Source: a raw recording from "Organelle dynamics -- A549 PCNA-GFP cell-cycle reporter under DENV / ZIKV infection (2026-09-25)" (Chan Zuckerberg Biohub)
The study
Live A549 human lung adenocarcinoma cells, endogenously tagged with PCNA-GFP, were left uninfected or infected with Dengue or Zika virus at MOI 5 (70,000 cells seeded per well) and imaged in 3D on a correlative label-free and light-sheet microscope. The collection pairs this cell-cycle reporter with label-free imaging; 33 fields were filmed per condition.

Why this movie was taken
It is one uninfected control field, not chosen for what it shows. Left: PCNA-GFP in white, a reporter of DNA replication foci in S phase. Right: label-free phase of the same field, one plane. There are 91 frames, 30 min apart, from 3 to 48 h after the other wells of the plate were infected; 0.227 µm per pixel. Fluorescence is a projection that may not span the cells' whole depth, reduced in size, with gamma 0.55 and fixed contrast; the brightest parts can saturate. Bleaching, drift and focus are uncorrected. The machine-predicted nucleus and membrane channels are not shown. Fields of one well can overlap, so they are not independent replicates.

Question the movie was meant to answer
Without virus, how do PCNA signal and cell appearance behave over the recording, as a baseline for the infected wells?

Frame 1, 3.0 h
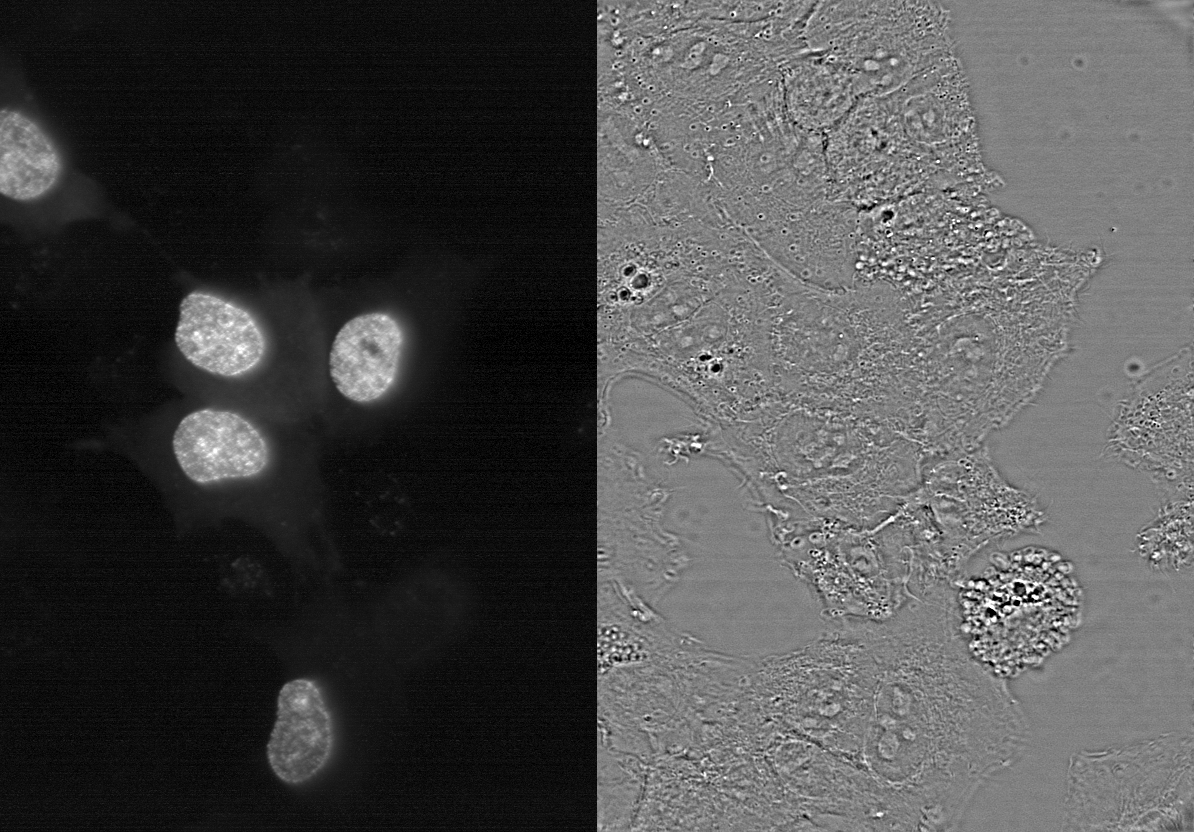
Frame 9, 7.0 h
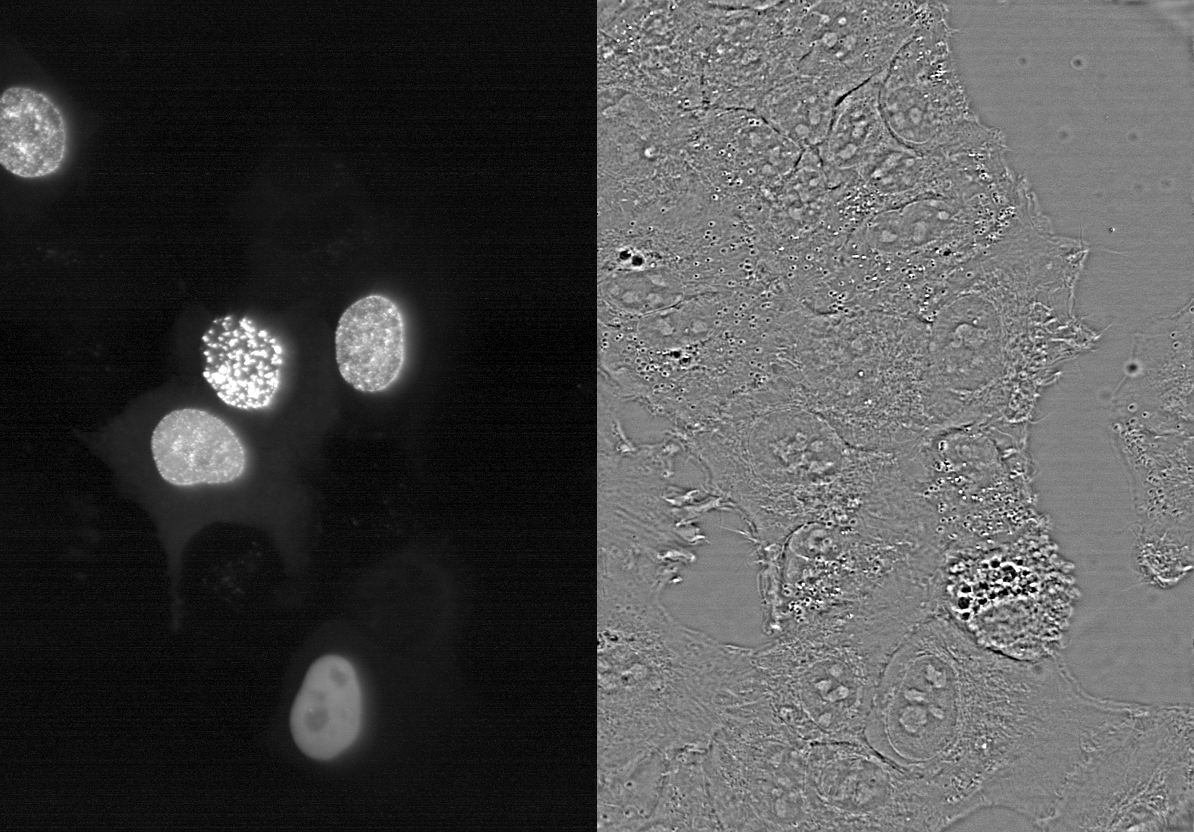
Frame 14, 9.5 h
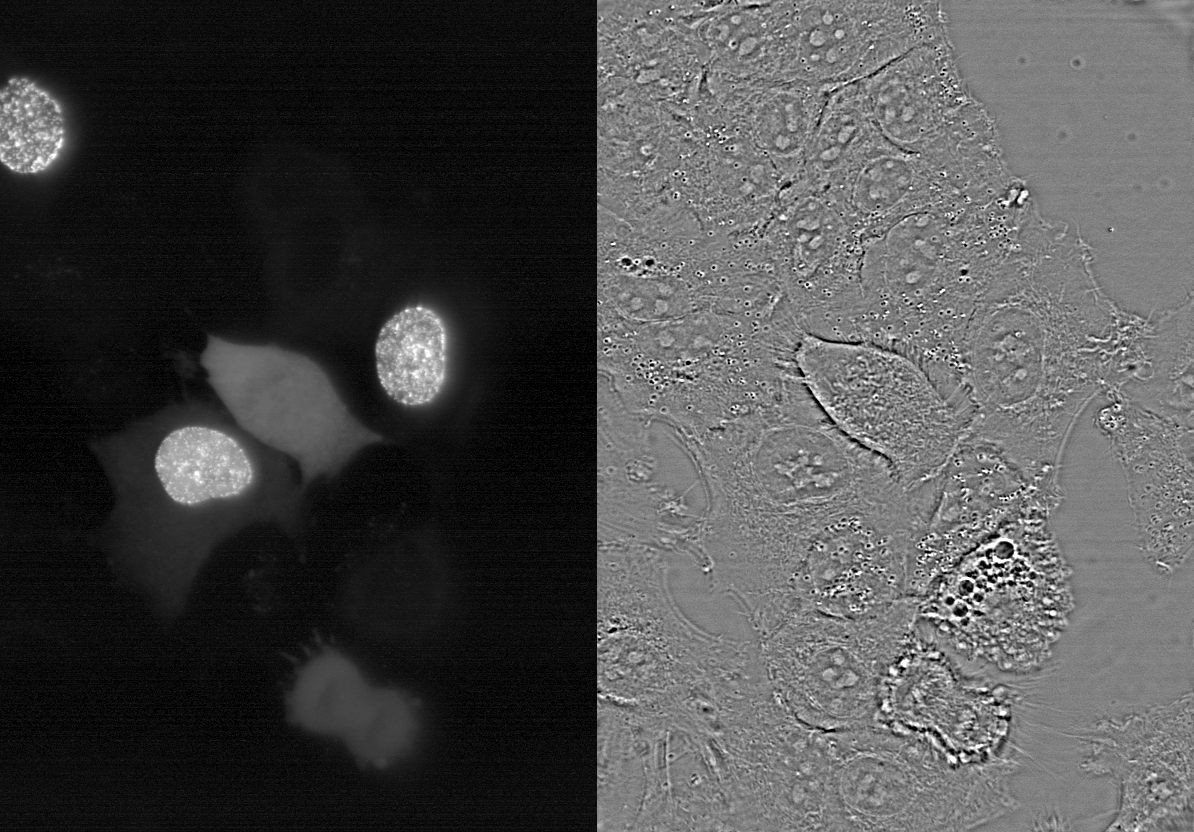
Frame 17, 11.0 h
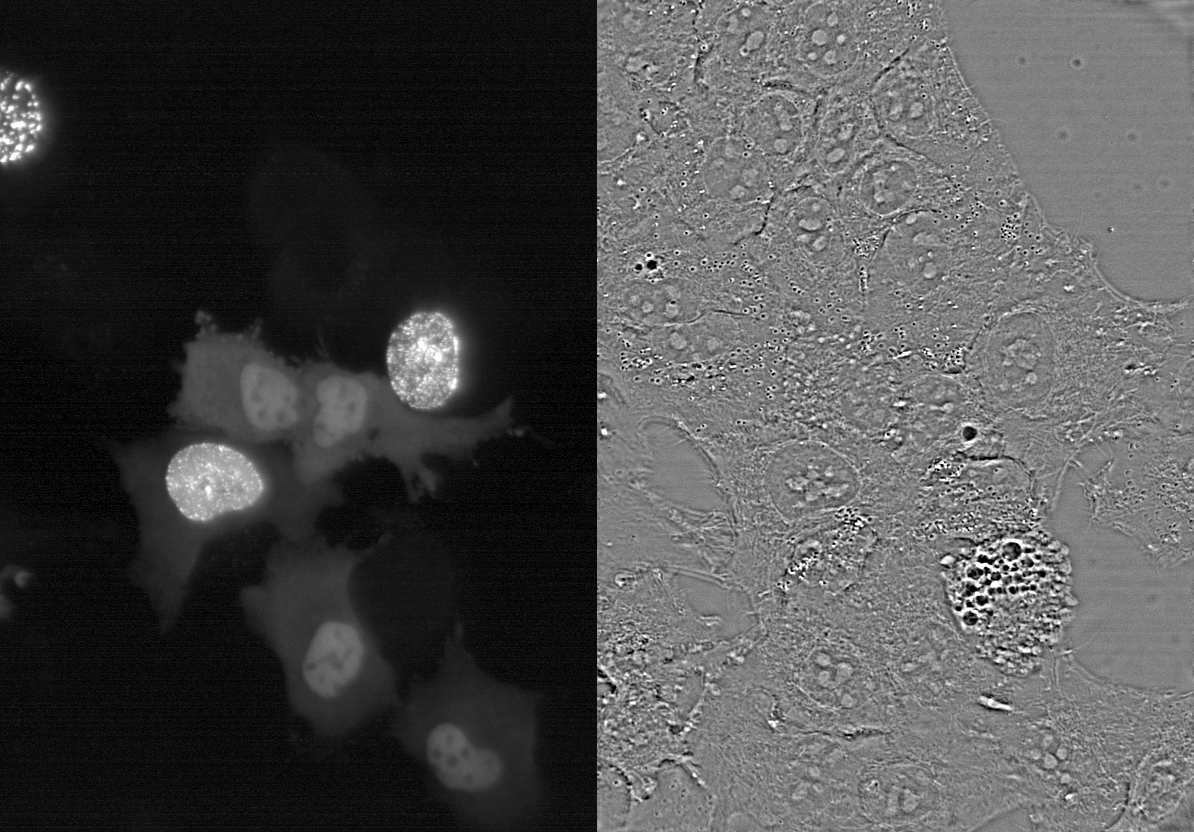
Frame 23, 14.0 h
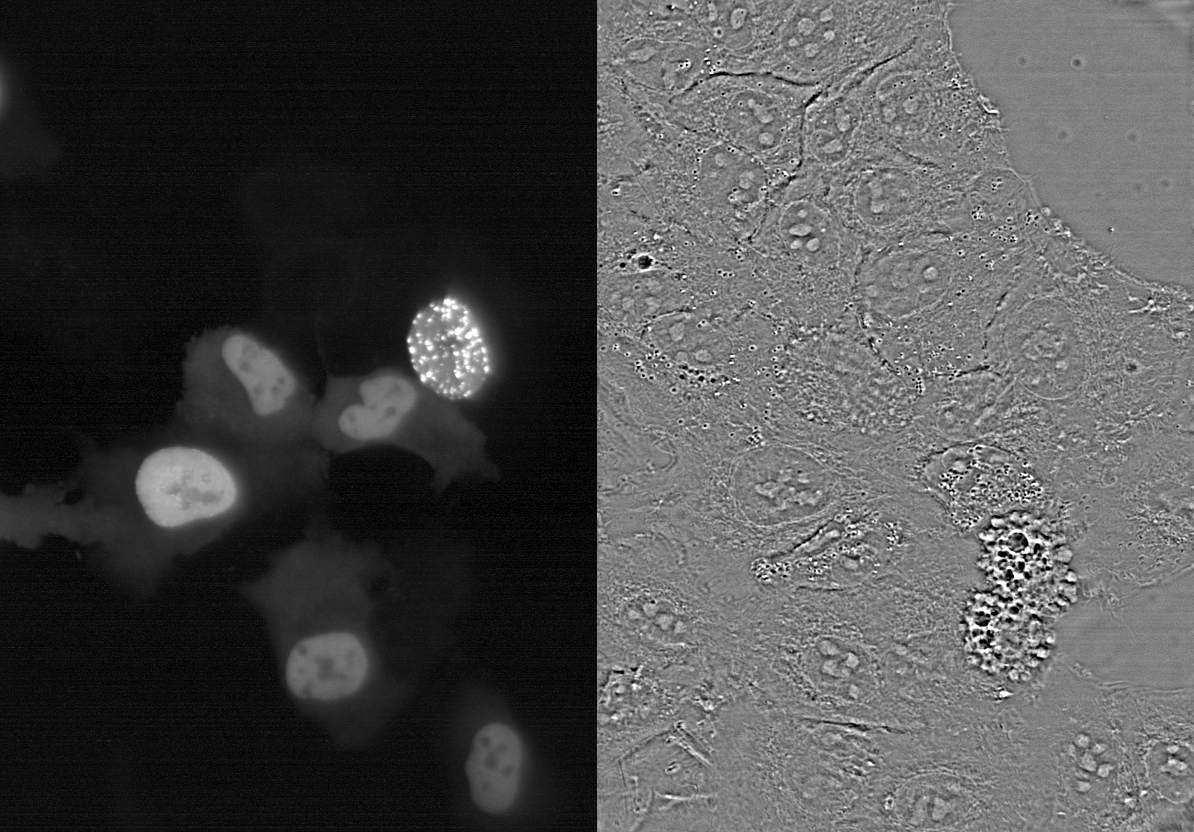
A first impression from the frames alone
A control cell probably re-replicates its genome without opening its nuclear envelope. Seen: PCNA foci fade by 14 h, the nucleus stays smooth for about 6 h, and foci reload at 20-20.5 h and persist until nearly 48 h. The nucleus grows from about 310 to 420 µm² (notes' measurements). PCNA stays nuclear in the frames between the two rounds, with no cell-wide spread like that in every labelled mitosis. Inference: an endocycle-like skip of mitosis rather than slippage after a failed mitosis. This would be a spontaneous polyploidisation event in an uninfected baseline, followed by a second S phase about twice the usual length.

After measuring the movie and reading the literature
A control cell began a second DNA-copying round undivided
In an uninfected lung cancer culture, one cell's DNA-copying marks vanished for about six and a half hours and then returned for an unusually long second round, with no division and no sign that its nucleus had opened in between.

No DNA, licensing or damage marker is present, so genome doubling and its cause are untested. What is seen is one cell, once.

A cell that has copied its DNA normally divides before copying it again. In this uninfected A549 field one cell did not: of 10 measured S-phase exits with a known outcome, 9 led to mitosis and this one to renewed PCNA foci in the same nucleus (fates).

Its foci fade by 13.5-14 h. For 6.5 h the nucleus is smooth; at 20.5 h foci return. During the gap PCNA stays nuclear and the branched nucleolar cluster persists in fluorescence and phase. All 12 consecutive pairs correlate at 0.95-0.98, against 0.35 when a neighbour enters mitosis. A hidden mitosis is very unlikely.

The second period opens with the fine, nucleolus-excluding pattern of early S, passes through later patterns and fades at about 48 h. It lasts 26-27 h, against 13-15.5 h in five complete S phases. The nucleus grows from about 346 to 480 µm². Mitotic bypass and a new S phase is the simplest reading.

Some measurements do not help it. Summed PCNA rose only 1.5-fold from gap to end and fluctuated in between. The gap nucleus matches two bright G2 neighbours, but a dim G2 neighbour had half the PCNA, and G1 nuclei can be large. The first round lacks the usual ending, so a paused, incomplete S phase remains possible.

That ending is the added finding. Ten of ten other S phases in four control fields finish with large bright foci, contrast 0.26-0.40, then collapse rapidly. This cell's late maximum was blunted (0.17), and its foci dwindled over 3 h and then 13 h. A giant nucleus in field 0295 shows the normal peak, so size alone does not explain it. Projection depth or clipping might blunt a peak; neither could produce a 6.5 h gap with unchanged nucleoli. Whether abnormal late replication caused the bypass is untested.

No repeat was seen in four more control fields or one dengue field, some viewed only at about 1.5 h steps. Fields share a well.

The kind of event is known: replication stress drives bypass without envelope breakdown, then a long S phase (PMC7619399), and PARP inhibition does so with a PCNA readout (PMC12871375). Those were induced; this cell was untreated apart from culture and imaging light. The record reports nothing on it. Next checks: DNA content and Geminin/Cdt1 in such cells, and a scan of all archive tracks for peakless S phases and what follows.

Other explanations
1) One incomplete S phase paused for 6.5 h and resumed: about 10%. For: no terminal bright-foci stage in the first round. Against: reloading begins with an early-S pattern and lasts about 26 h, longer than 5 of 5 complete S phases.
2) Failed mitosis or slippage hidden between frames: under 2%. Against: nucleolar pattern kept in 12 of 12 pairs, while the known mitosis drops to 0.35.
3) Repair-type PCNA loading in an arrested G2 cell: about 4%. Against: ordered early to late-like patterns and about 40% nuclear growth. No damage marker to test it.
4) First foci not S phase, with a single G1-S in an already large nucleus: about 3%. For: large nuclei can be smooth before S (field 0295). Against: foci at 3-13 h resemble S-phase neighbours and the nucleus was only 277 µm² at 4 h. Prior polyploidy is not excluded.
5) Artefact (projection, focus, bleaching, tracking): under 1% for the gap and reloading. A thick nucleus, partial-depth projection or clipping (up to about 5% of pixels at 32-34 h) could blunt the late peak, about 20-25%.

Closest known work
Nearest: PMC7619399 (opened by passages): cyclin E or aphidicolin replication stress causes G2 arrest, p53-dependent mitotic bypass without nuclear envelope breakdown, a G1-like phase, then S; S after bypass is longer (18 versus 8 h) in U2OS. Same: sequence and long second S. Differs: induced, FUCCI/H2B readout, U2OS/RPE1, mean G2 before bypass about 23 h versus 6.5 h for the whole gap here. Left as new: one untreated A549 example with blunted, gradual endings of both focus periods.
PMC12871375 (opened by passages): PCNA imaging of PARP-inhibitor-induced G2 exit and second S in breast cancer cells; same readout and outcome, drug-induced.
PMC8986533 (opened by passages): induced tetraploid RPE-1 cells have fewer PCNA foci, longer early S and DNA damage in the first S phase. Partly fits weak foci; but they report a longer early S, whereas here the late part is stretched.
PMC12316910 (opened by passages): G2 damage collapses RPE1 cells from G2 to arrested tetraploid G1; here foci returned.
PMC5364389 (opened by passages): spontaneous S-phase damage raises p21; no second S phase in the passages read.
PMC4224386 (opened by passages): Nutlin-induced tetraploid arrest and endoreduplication in HCT116.
PMC6199859 (abstract only): staurosporine produces polyploid A549 cells.

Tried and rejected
Hidden envelope opening: rejected by nucleolar correlation with a mitotic positive control. Ordinary newborn G1: disfavoured by size and PCNA, not excluded by them alone. Other large nuclei as repeats: those in fields 0295 and 0350 show only one S phase in view. Summed PCNA as DNA content: dropped, because neighbours differ about twofold and the projection may miss depth. An earlier estimate of roughly 25 exits to mitosis was by eye and not tabulated; it is replaced by the 9 measured, followed exits. Late cytoplasmic PCNA rise (about 0.3): not pursued, because a bright neighbour and horizontal bands overlap. Last search refused, quota used.

